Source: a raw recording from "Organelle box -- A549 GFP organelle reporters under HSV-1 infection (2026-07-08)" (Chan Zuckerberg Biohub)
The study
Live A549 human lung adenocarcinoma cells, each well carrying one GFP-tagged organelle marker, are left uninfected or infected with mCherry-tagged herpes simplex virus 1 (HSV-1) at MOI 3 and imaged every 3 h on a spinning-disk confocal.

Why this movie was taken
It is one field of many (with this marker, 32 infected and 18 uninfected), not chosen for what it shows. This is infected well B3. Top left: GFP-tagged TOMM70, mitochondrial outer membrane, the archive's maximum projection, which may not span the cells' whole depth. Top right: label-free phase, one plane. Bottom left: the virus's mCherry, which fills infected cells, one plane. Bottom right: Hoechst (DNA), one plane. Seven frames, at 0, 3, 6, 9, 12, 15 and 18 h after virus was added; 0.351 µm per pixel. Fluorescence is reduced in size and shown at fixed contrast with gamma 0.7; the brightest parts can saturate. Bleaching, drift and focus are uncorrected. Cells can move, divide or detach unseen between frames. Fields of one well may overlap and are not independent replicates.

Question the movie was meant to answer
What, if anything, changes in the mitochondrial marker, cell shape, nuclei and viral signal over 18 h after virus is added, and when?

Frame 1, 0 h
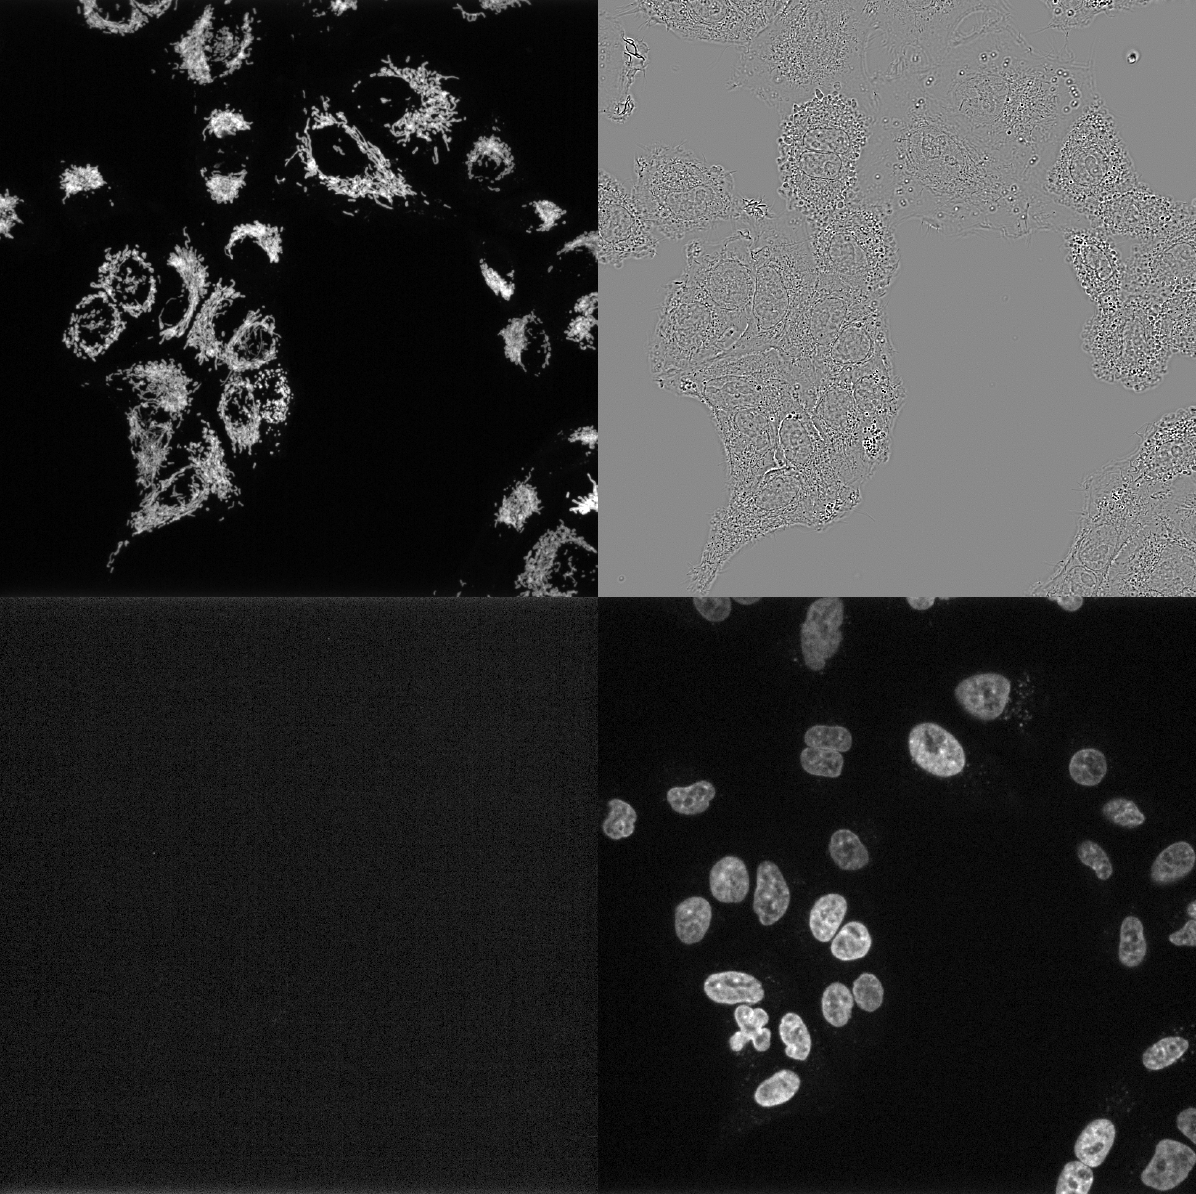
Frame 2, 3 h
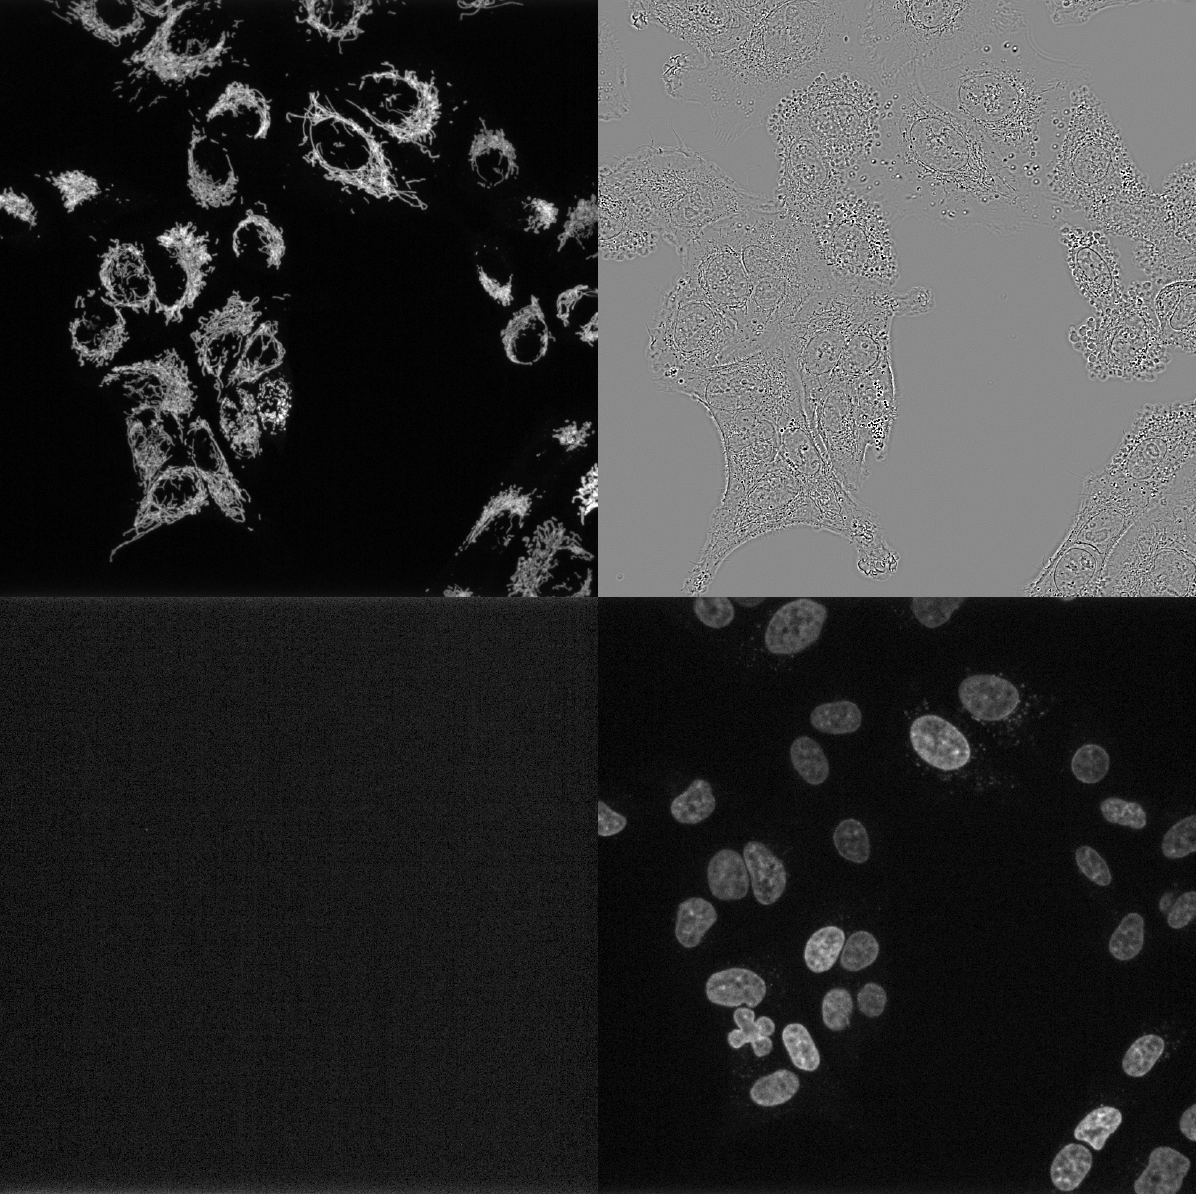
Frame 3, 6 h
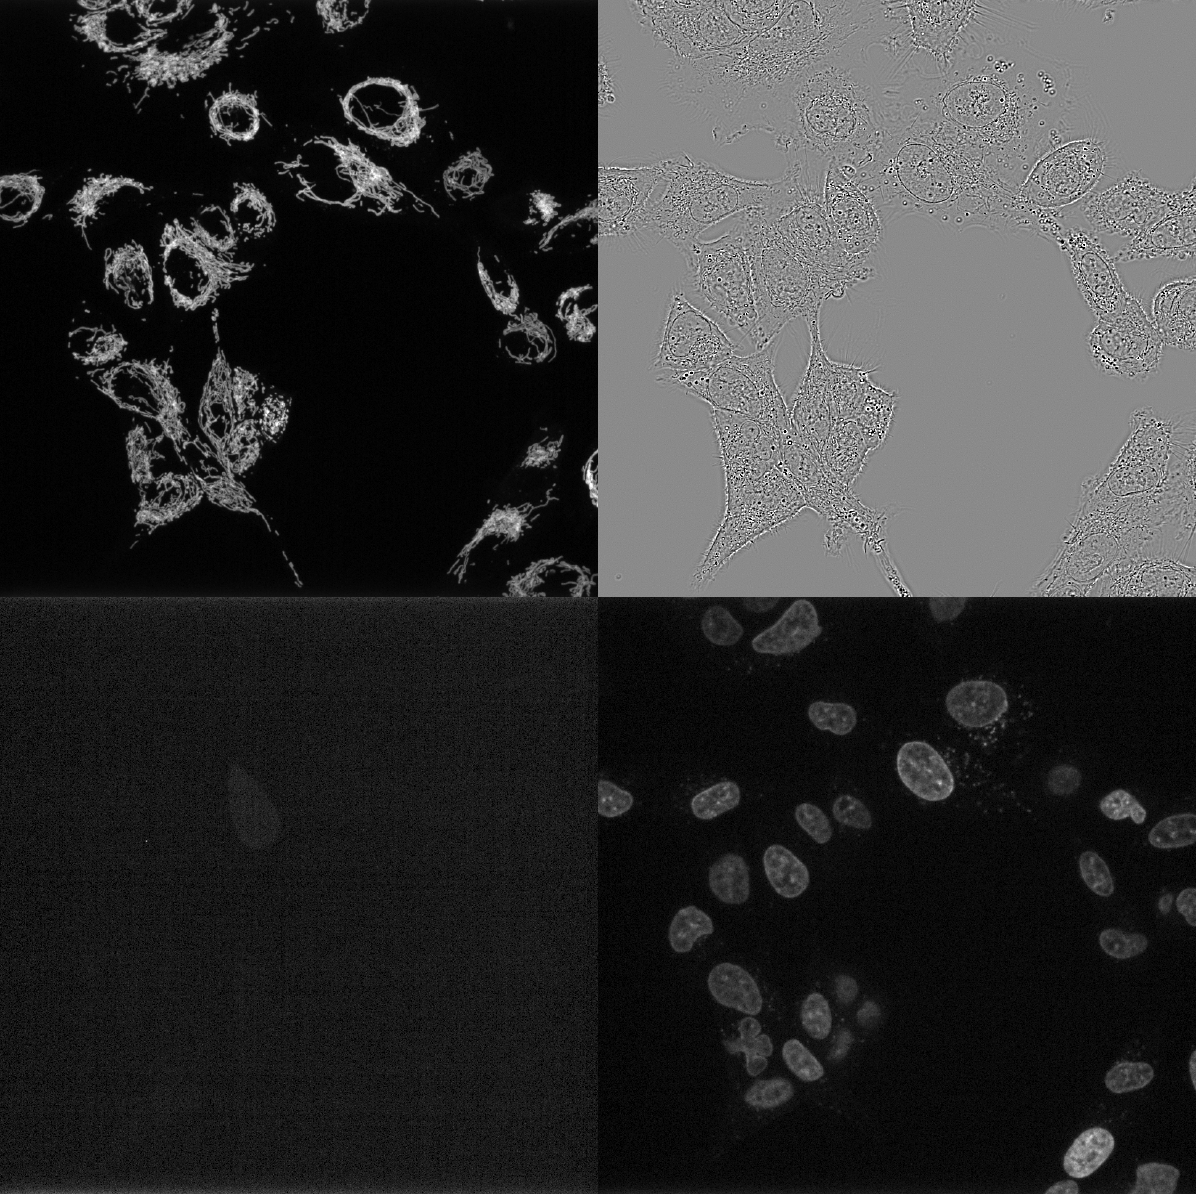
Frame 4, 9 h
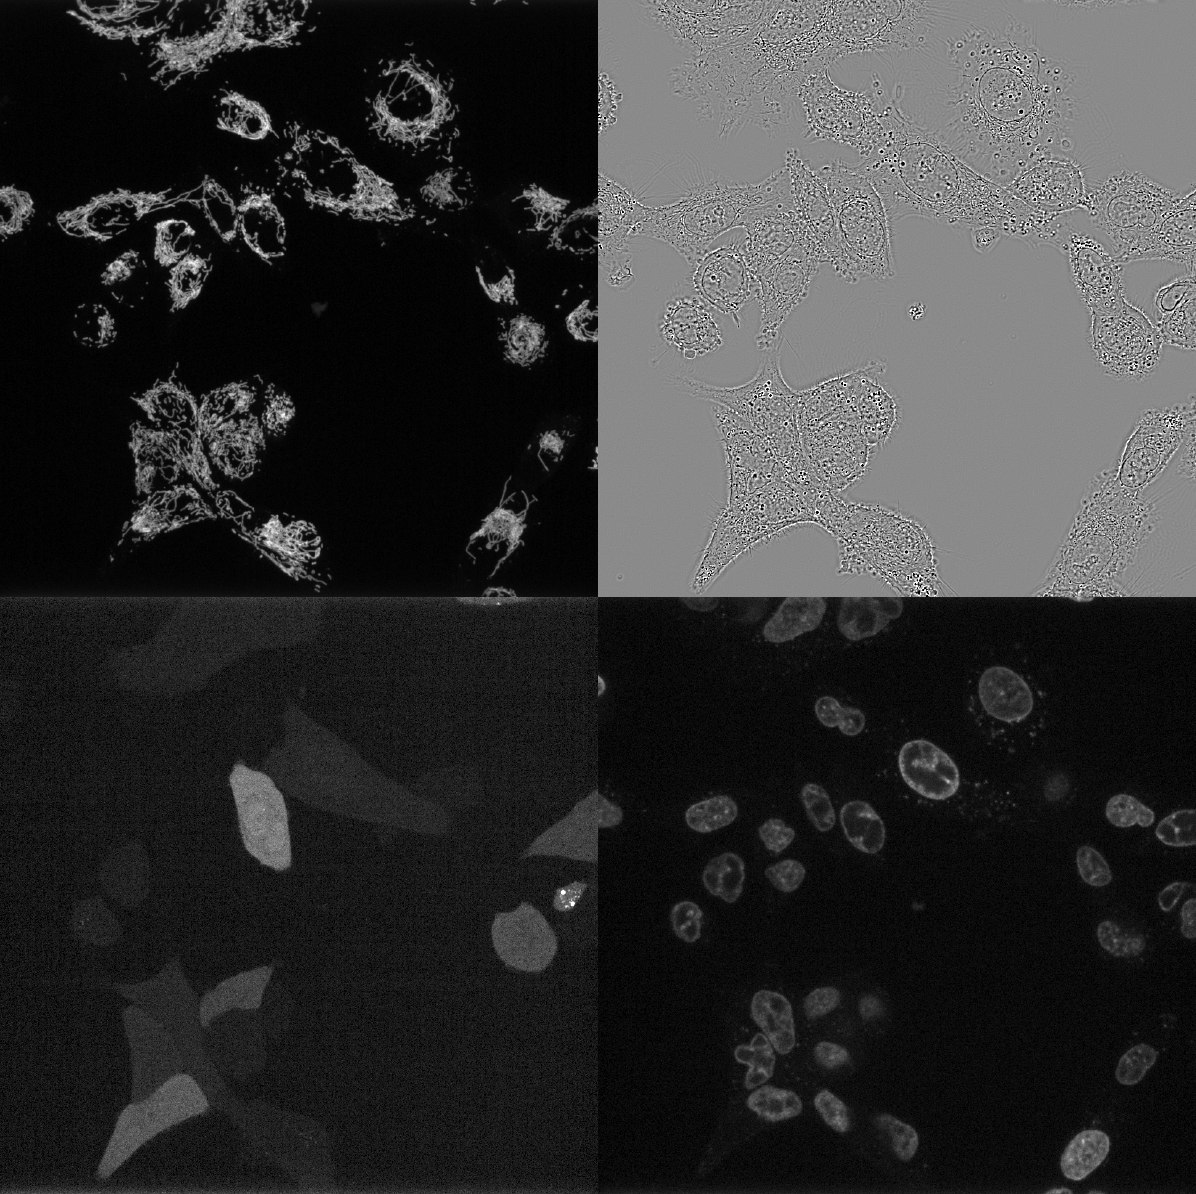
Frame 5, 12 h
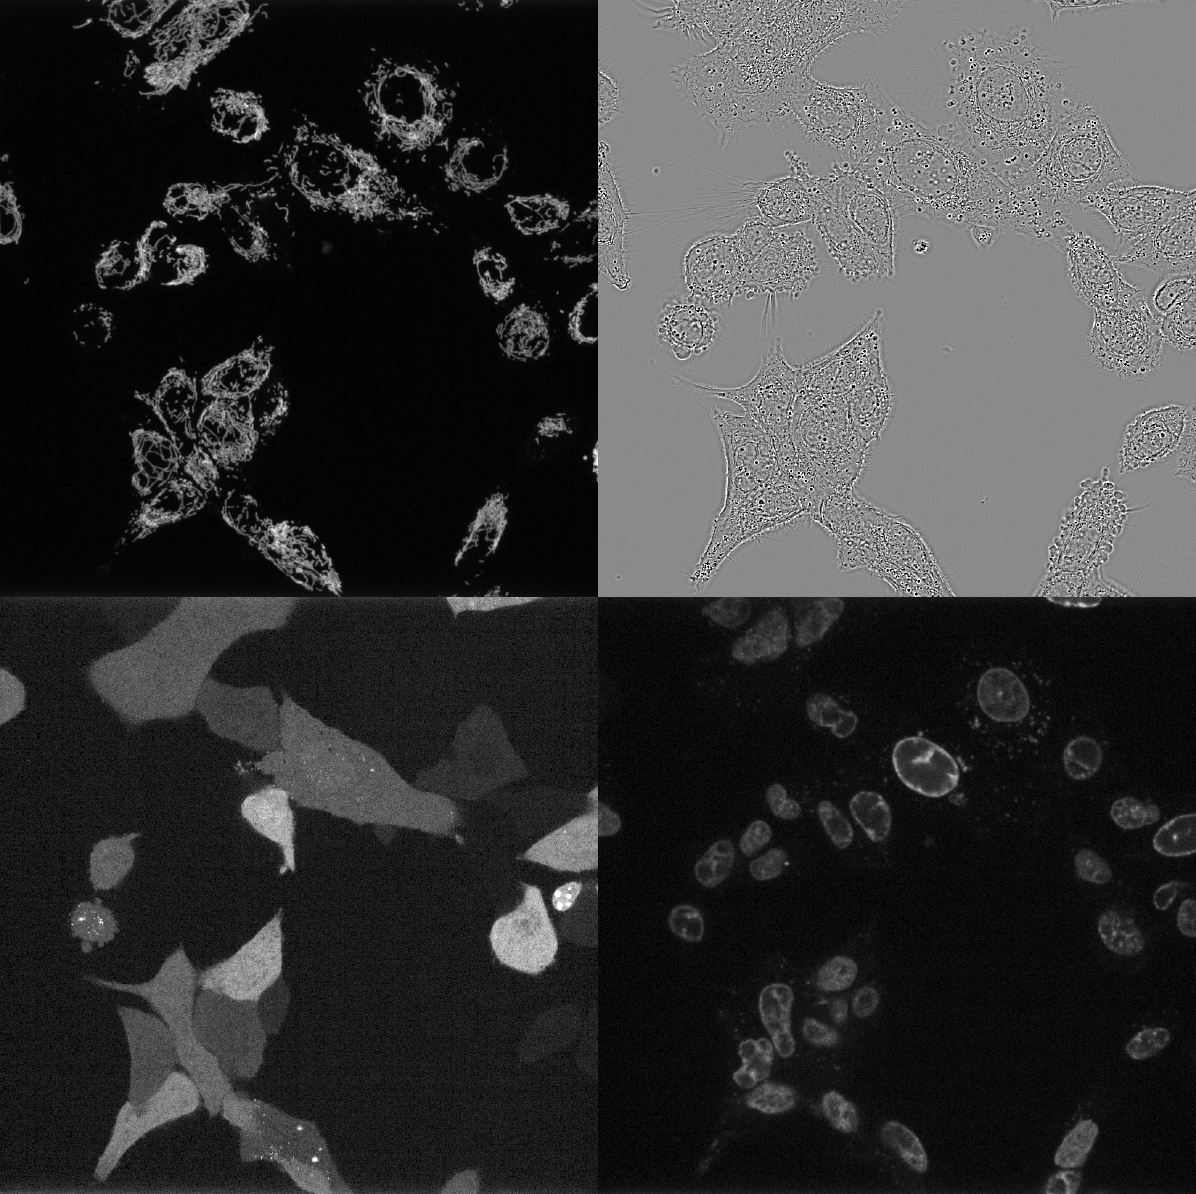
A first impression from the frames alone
Cells retract and the island splits before nearly all of them show viral reporter. Seen: between 3 and 6 h the island opens a gap, margins smooth and covered area falls (about 62% to 56% in the notes) while only one cell has detectable mCherry. The notes report the same direction in two other infected fields and continued spreading in three uninfected ones. Inference: either infection changes adhesion or contractility before the reporter is detectable, or something in the inoculum or in signals from infected cells acts on all cells. The first would make shape an earlier readout than the reporter.

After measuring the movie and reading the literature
Infected cells pull in before virus reporter glows
In three filmed fields given herpes virus, 31 of 41 lung cells that had pulled in their edges between 3 and 6 hours did not yet show the virus's red signal, while cells in three fields without virus mostly kept spreading.

The test that would settle the cause, a mock or inactivated inoculum, is not in this dataset, so what follows is an order of events and not a mechanism.

A549 cells without virus spread into empty space for the whole movie. Cells given HSV-1 in the main field spread for 3 h, then reversed: covered area fell from 60.6 to 54.6 % between 3 and 6 h, with 11.8 % of cell area lost and 2.1 % gained. The island opens a gap and its margins turn smooth and concave, some already at 3 h. Two infected fields of a second well lost 12.8 and 7.9 %; three uninfected fields in two wells lost 0.8-2.3 % and grew. Phase is a single plane, so the GFP projection cannot have produced this.

Most retracting cells are not yet red. Assigning lost area to the nearest nucleus, 41 of 96 cells in infected fields were retracting at 6 h, against 3 of 134 in controls, and 31 of those 41 had no detectable mCherry. Of the 31, 23 could be followed until they turned red, 17 of them by the next frame; 8 were lost; none was seen to stay negative. The links are approximate over 3 h gaps. In C3_13 a quarter of the cell area was already red at 6 h, so the order is less clean there.

Several measurements limit the claim. 46 of 77 red-negative cells were not retracting at 6 h, and red cells retracted at least as often (10 of 19), so shape is not a complete early marker. C3_13 was already shrinking at 0-3 h. Distance to red cells gave opposite answers in different fields. Hoechst was dimmer in red-negative nuclei, but already at 3 h, and chromatin texture was unchanged, so I have no independent proof that these cells were infected when they pulled in. Because nearly all cells turn red, later redness cannot show that retraction predicts it.

The likeliest reading is ordinary early cytopathic effect ahead of a slow or weak reporter. A CMV-driven HSV-1 mCherry in Vero cells came on mostly at 100-300 min, earlier than here, so a faster reporter might precede the retraction. The nearest label-free study saw HSV-1 shape change from 8-10 h but did not sample 3-6 h; for adenovirus in A549 the reporter came first. What is left as new is the 3-6 h timing in A549 and its order relative to this mCherry. I found that nowhere in print, in limited searches. The claim covers three infected fields in two wells.

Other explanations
1. Inoculum or medium difference acting on all cells, about 12 %. For: no mock inoculum described; Hoechst falls faster in virus wells from 3 h; C3_13 already shrinks at 0-3 h. Against: B3 and C3_7 spread at 0-3 h. Not testable here.
2. Signals from the first infected cells to neighbours not yet infected, about 8 %. Lost-area rate near (<10 um) v far (>30 um) from red cells: B3 6.4 v 10.6 %, C3_13 8.2 v 15.7 %, C3_7 8.6 v 3.6 %. Mixed, so it neither supports nor excludes this. Against: almost no lasting bystanders exist.
3. Well position or starting density (58-72 % infected v 65-79 % control at 0 h), about 5 %. Against: A3_6 starts at 65 %, below both C3 fields, and spreads.
4. Focus, drift, segmentation or display artefact, below 2 %. Phase is one plane, not a projection, so the projection cannot create it; gaps are visible by eye; shifts at most 8 px, corrected; three thresholds agree. mCherry is one plane at 8 bits, so weak or out-of-plane red can be missed and 'red-negative' means below detection; only 2-3 % of pixels sit at zero at 6 h, so black-point clipping is minor. The 3 h spacing can hide order within a step.

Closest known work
Nearest: PMC6249643 (opened, passages read): label-free holo-tomography of HSV-1-GFP (CMV promoter) in HeLa, MOI 10, at 0 and 8-16 h; CPE seen from 8-10 h. Same: label-free shape change in live HSV-1-infected cells. Differs: other cell line, no 3-6 h sampling, no order of shape and reporter for HSV in the passages read.
PMC11180103 (opened, passages): label-free CPE detector including A549 and HSV; for adenovirus in A549 the reporter generally preceded CPE, the opposite order, with daily images.
PMC5671993 (opened, passages): HSV-1 mCherry (CMV, Vero, MOI 5), most onsets at 100-300 min and spread over more than 3 h. Earlier than here, so this reporter may be later or less sensitive.
PMC10374626 (opened, passages): fixed HeLa and A549; a smaller, rounder subpopulation has high viral gene expression at 12 h.
PMC10385634 (opened, passages): Rap1b activation from 6 h and actin remodelling with HSV-1, linked to ICP4; possible mechanism, untested here.
PMC5676043 (opened, passages): time-lapse HSV-1 in H1299; no early retraction in the passages read.
PMC13431605 (not opened, abstract only): US3-dependent F-actin remodelling.
Left as new: only the timing in A549 at 3-6 h and its order relative to this mCherry.

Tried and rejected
Raw mCherry averages without flat-fielding were misleading at the panel edges; replaced by a control-derived template. Distance of lost area to red cells: mixed. Hoechst texture and rim/core as an infection clock: no usable signal at 6 h. Whether retracting red-negative cells turn red sooner than non-retracting ones was not tested; nearly all turn red. The full 32 + 18 fields could not be opened. D3_7 at 18 h excluded. Not runnable: mock or inactivated inoculum, immediate-early reporter, adhesion marker, minute-scale frames.

